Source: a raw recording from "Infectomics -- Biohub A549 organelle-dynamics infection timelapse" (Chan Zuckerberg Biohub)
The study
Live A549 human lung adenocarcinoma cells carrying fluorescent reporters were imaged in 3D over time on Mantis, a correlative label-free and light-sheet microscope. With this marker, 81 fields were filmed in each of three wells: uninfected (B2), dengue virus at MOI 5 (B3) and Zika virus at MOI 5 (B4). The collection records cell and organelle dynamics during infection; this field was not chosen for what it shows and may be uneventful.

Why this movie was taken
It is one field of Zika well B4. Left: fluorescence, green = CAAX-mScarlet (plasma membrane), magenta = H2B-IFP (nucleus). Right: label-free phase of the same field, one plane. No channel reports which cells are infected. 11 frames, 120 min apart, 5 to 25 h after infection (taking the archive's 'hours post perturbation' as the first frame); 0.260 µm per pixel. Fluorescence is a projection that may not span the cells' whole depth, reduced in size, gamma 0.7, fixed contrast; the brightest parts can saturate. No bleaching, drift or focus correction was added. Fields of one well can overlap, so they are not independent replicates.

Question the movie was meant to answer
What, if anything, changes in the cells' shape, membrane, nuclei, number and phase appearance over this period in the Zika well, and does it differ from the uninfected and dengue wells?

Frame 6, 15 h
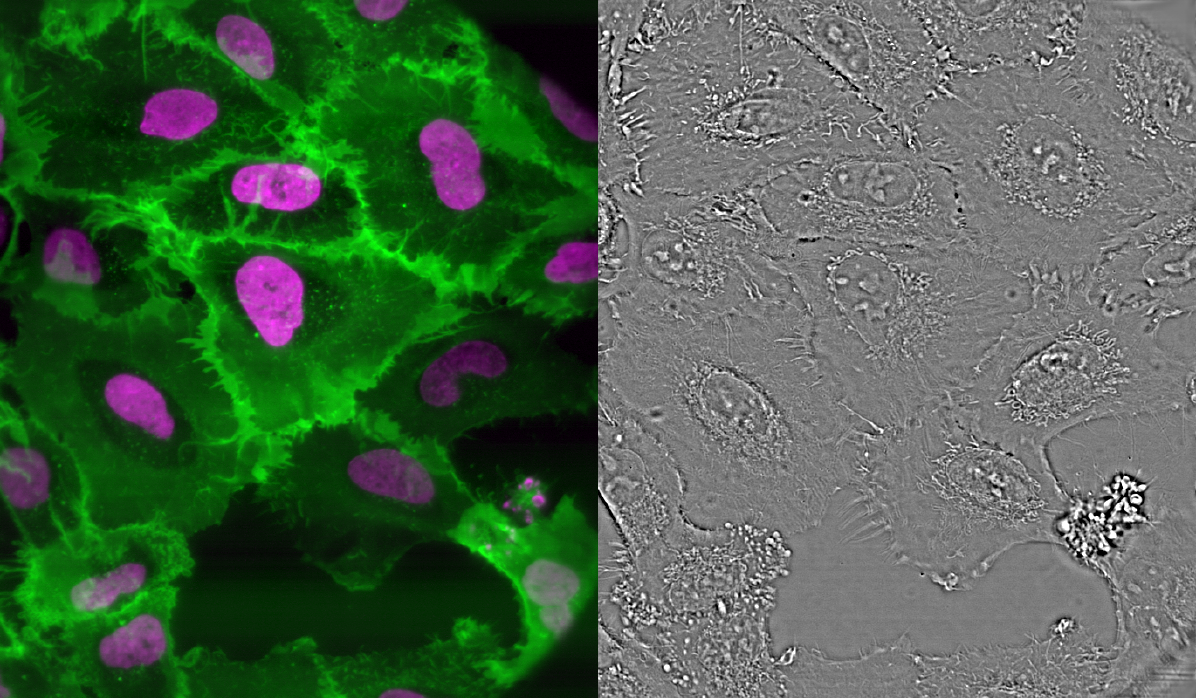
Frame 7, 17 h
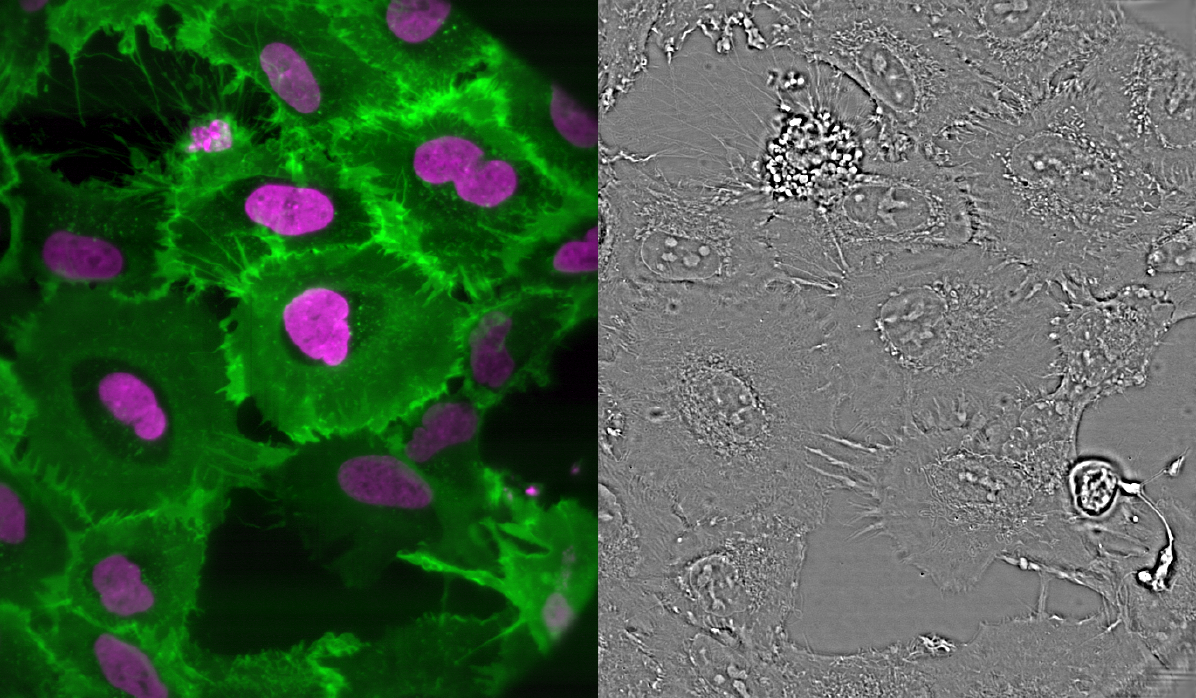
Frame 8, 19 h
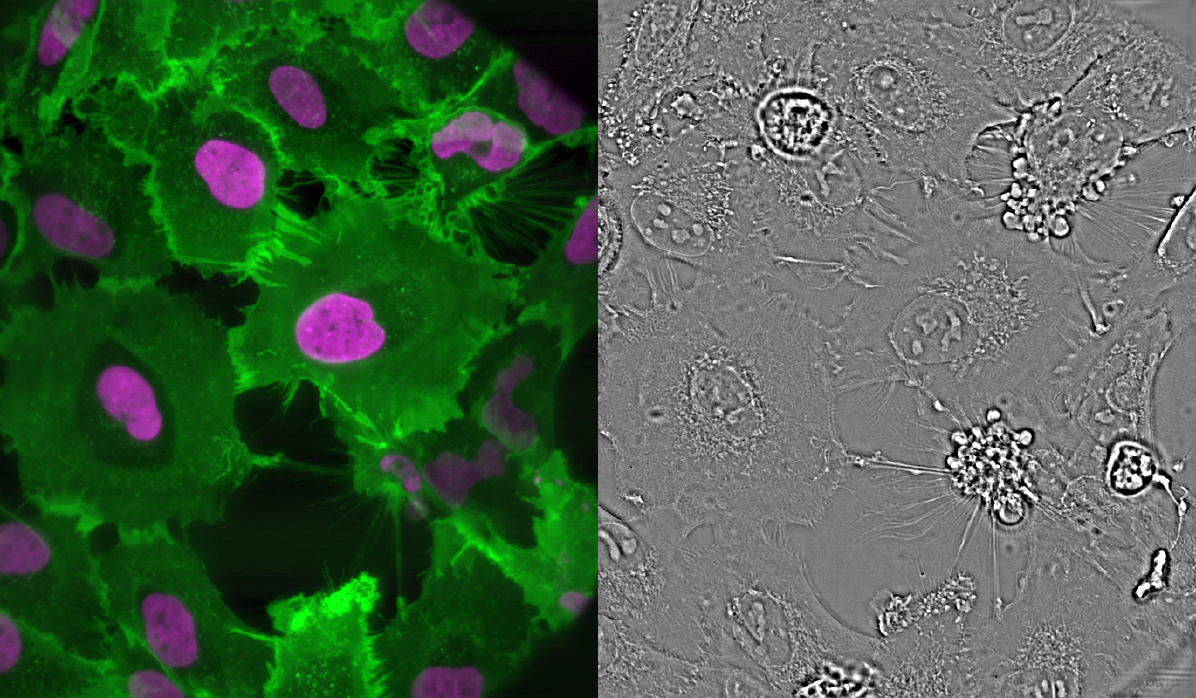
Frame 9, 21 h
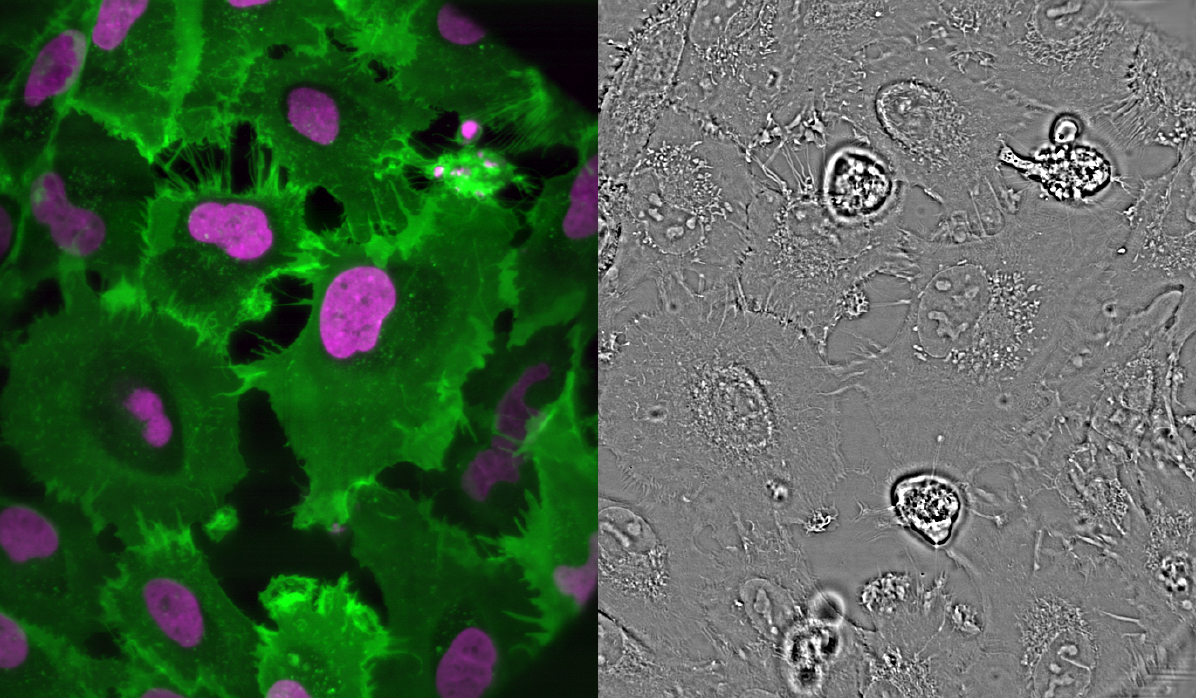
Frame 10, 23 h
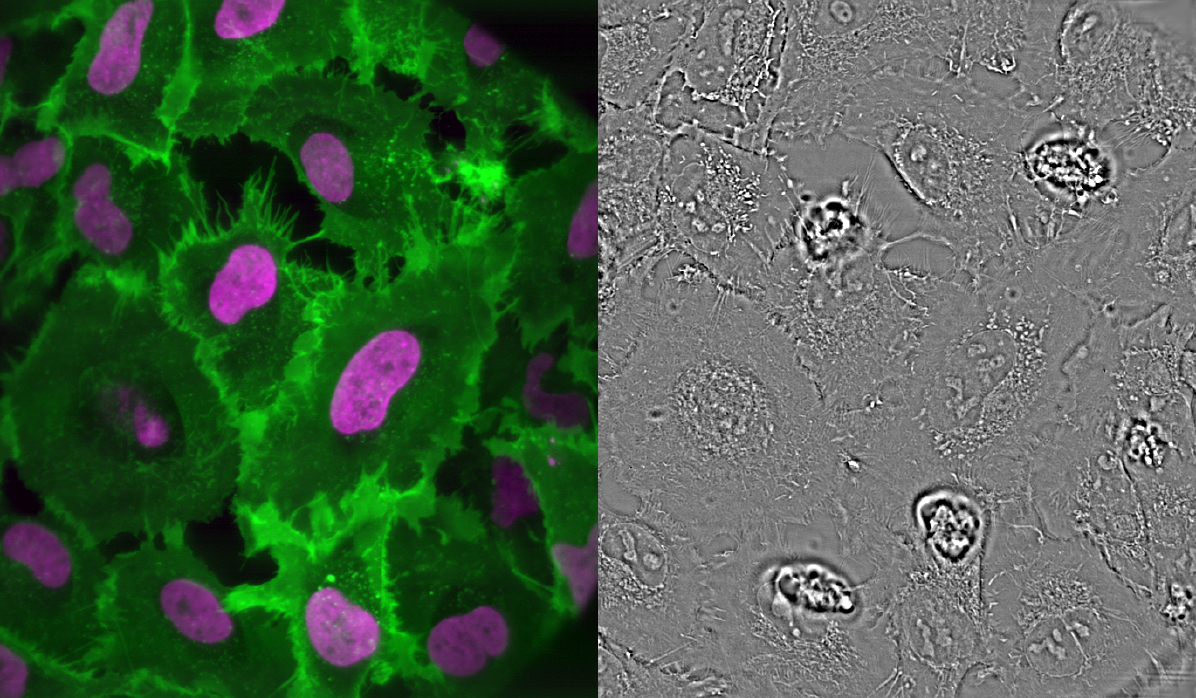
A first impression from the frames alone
The nucleus drifts off centre in its CAAX-poor zone before most of its H2B leaves the image, while the cell stays spread. Seen: the cell already had a CAAX-poor oval around a roughly central nucleus at 5 h. By 15-19 h the nucleus lies toward one side of that oval. At 21 h only a pinched part remains bright, and at 23-25 h one lump remains with a faint oval. The earlier notes record a full-sized nuclear outline in phase at 21 h, a granular zone over it at 23 h and no blebbing. Inference: the CAAX-poor zone may mark where the cell is too tall for its upper membrane to fall within the projected depth. Slow displacement and then tilting or lifting of the nucleus would then explain both signals. Perinuclear organelles, possibly including viral membranes, could push it. The halo predates the H2B loss by 16 h, so the halo itself is weak evidence for a late viral effect. Real chromatin redistribution inside an intact envelope remains an alternative.

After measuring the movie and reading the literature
Most of one nucleus dims without drifting first
In one spread cell from a Zika-treated well, the main lobe of a two-lobed nucleus dims about tenfold while its outline stays and the small lobe stays bright, more likely because that lobe left the imaged depth than because its chromatin was lost, though these images cannot prove it.

The test that would decide this, nuclear height in the 3D stack, cannot be run from these projections. Limited projection depth could itself have produced the apparent loss, and is the leading explanation.

In 1 cell of the Zika well, a notched nucleus in a CAAX-poor oval loses most of its H2B image between 19 and 23 h while the cell stays spread. Signal falls to 26-40% and bright area from 220 to 59-103 µm². That much of the observation is confirmed.

The slow drift before fading is not. The nucleus is modestly off centre at 15-19 h (0.17-0.28 of the oval), but no more than at 13 h (0.27), and the highest value is at 7 h (0.39). At 21 and 25 h the full faint outline stays within that range; only the bright remnant, one end of the nucleus, looks displaced (8 of 11 fits usable).

At high gain the main lobe is still there, about tenfold dimmer, while the small lobe beyond the notch stays bright and gains nothing. At 21 h an oblique front divides bright from dim. Neighbouring nuclei stay sharp. Total signal partly recovers by 25 h. Together these favour a lobe that moved out of range, probably by tilting at the constriction.

Several measurements weaken this. My first blur comparison mixed the two lobes and is withdrawn. Measured against its own interior, the dim lobe's edge is 2.88 µm at 21 h but only about 2.0 µm at 23-25 h; a synthetic lobe merely dimmed gives 1.56-1.71 µm and one with 2-4 px blur gives 1.76-2.39 µm. Five of 347 other nucleus-frames reach 2 µm. Outline area fits simple dimming equally well. A phase test along the contour failed to separate the lobes as predicted, scoring the main lobe 3.4 and the small lobe 2.3 at 25 h, so the granular cover is seen only by eye. I put leaving the imaged depth at about 68% and real chromatin loss or redistribution at about 17%.

The event was found in 0 of 5 other movies, among candidates inspected. CAAX-poor rings are common without virus, in 17-35% of uninfected nucleus-frames. No channel marks infection, so nothing here ties this cell to Zika. The nearest opened work shows Zika replication vesicles gathering beside the nucleus in A549 cells, and ER compartments converging there from about 16 h in HeLa. A push from such a mass is possible but untested. What is seen is a dimmed lobe with a persisting outline; movement, direction and cause are inference.

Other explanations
1) H2B loss or redistribution inside an intact envelope, about 17%. For: modest blur at 23-25 h, mottling, a phase contour score still 3.4 for the main lobe at 25 h. Against: the small lobe does not gain, total signal partly returns, the edge is blurred at 21 h.
2) Rupture or early death, about 6%. Against: no fragments, blebbing or visible cytoplasmic H2B, cell spread to 25 h; dying cells look different.
3) Whole-field focus drift or bleaching, about 3%. Against: other nuclei stay sharp and the small lobe stays bright. Median nuclear brightness in the field does fall, 125 to 73, but gradually.
4) Another object or optical shadowing over the lobe, about 6%. Against: no second outline seen; shadowing was not tested.
Cause (viral membranes, aggresome, lost apical actin compression, ordinary nuclear movement) is untested.

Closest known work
Nearest opened: PMC13288479 (passages): in A549 cells, Zika and West Nile replication vesicles gather on one side of the nucleus at the MTOC in a vimentin cage. Same cell line, virus and period. Differs: fixed staining; the passages read show no lobe leaving the plane. What is left as new is only one live, unexplained nuclear event with no infection marker.
PMC10754076 (opened at passages): live Zika ER compartments converge near the nucleus from about 16 h in HeLa; no nuclear lifting in passages read.
PMC5974301 (opened at passages): STEF depletion disrupts the actin cap and raises nuclear height in fibroblasts; no infection.
Not opened, abstracts only: PMC12968617 (vimentin cages), PMC9120458 (ER and in-plane nuclear position).

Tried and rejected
Withdrawn: my whole-nucleus edge-width ranking, confounded by mixed bright and dim lobes; replaced by a main-lobe-only measure with synthetic dimmed and blurred controls. Long-axis edge widths also unreliable. Two oval segmentations leaked or failed, replaced by ellipse fits. Phase-contour test inconclusive. In a check the printed noise for 13 h and before is inflated by neighbouring nuclei and was not used. Literature searches for tilting or lifting found nothing close.

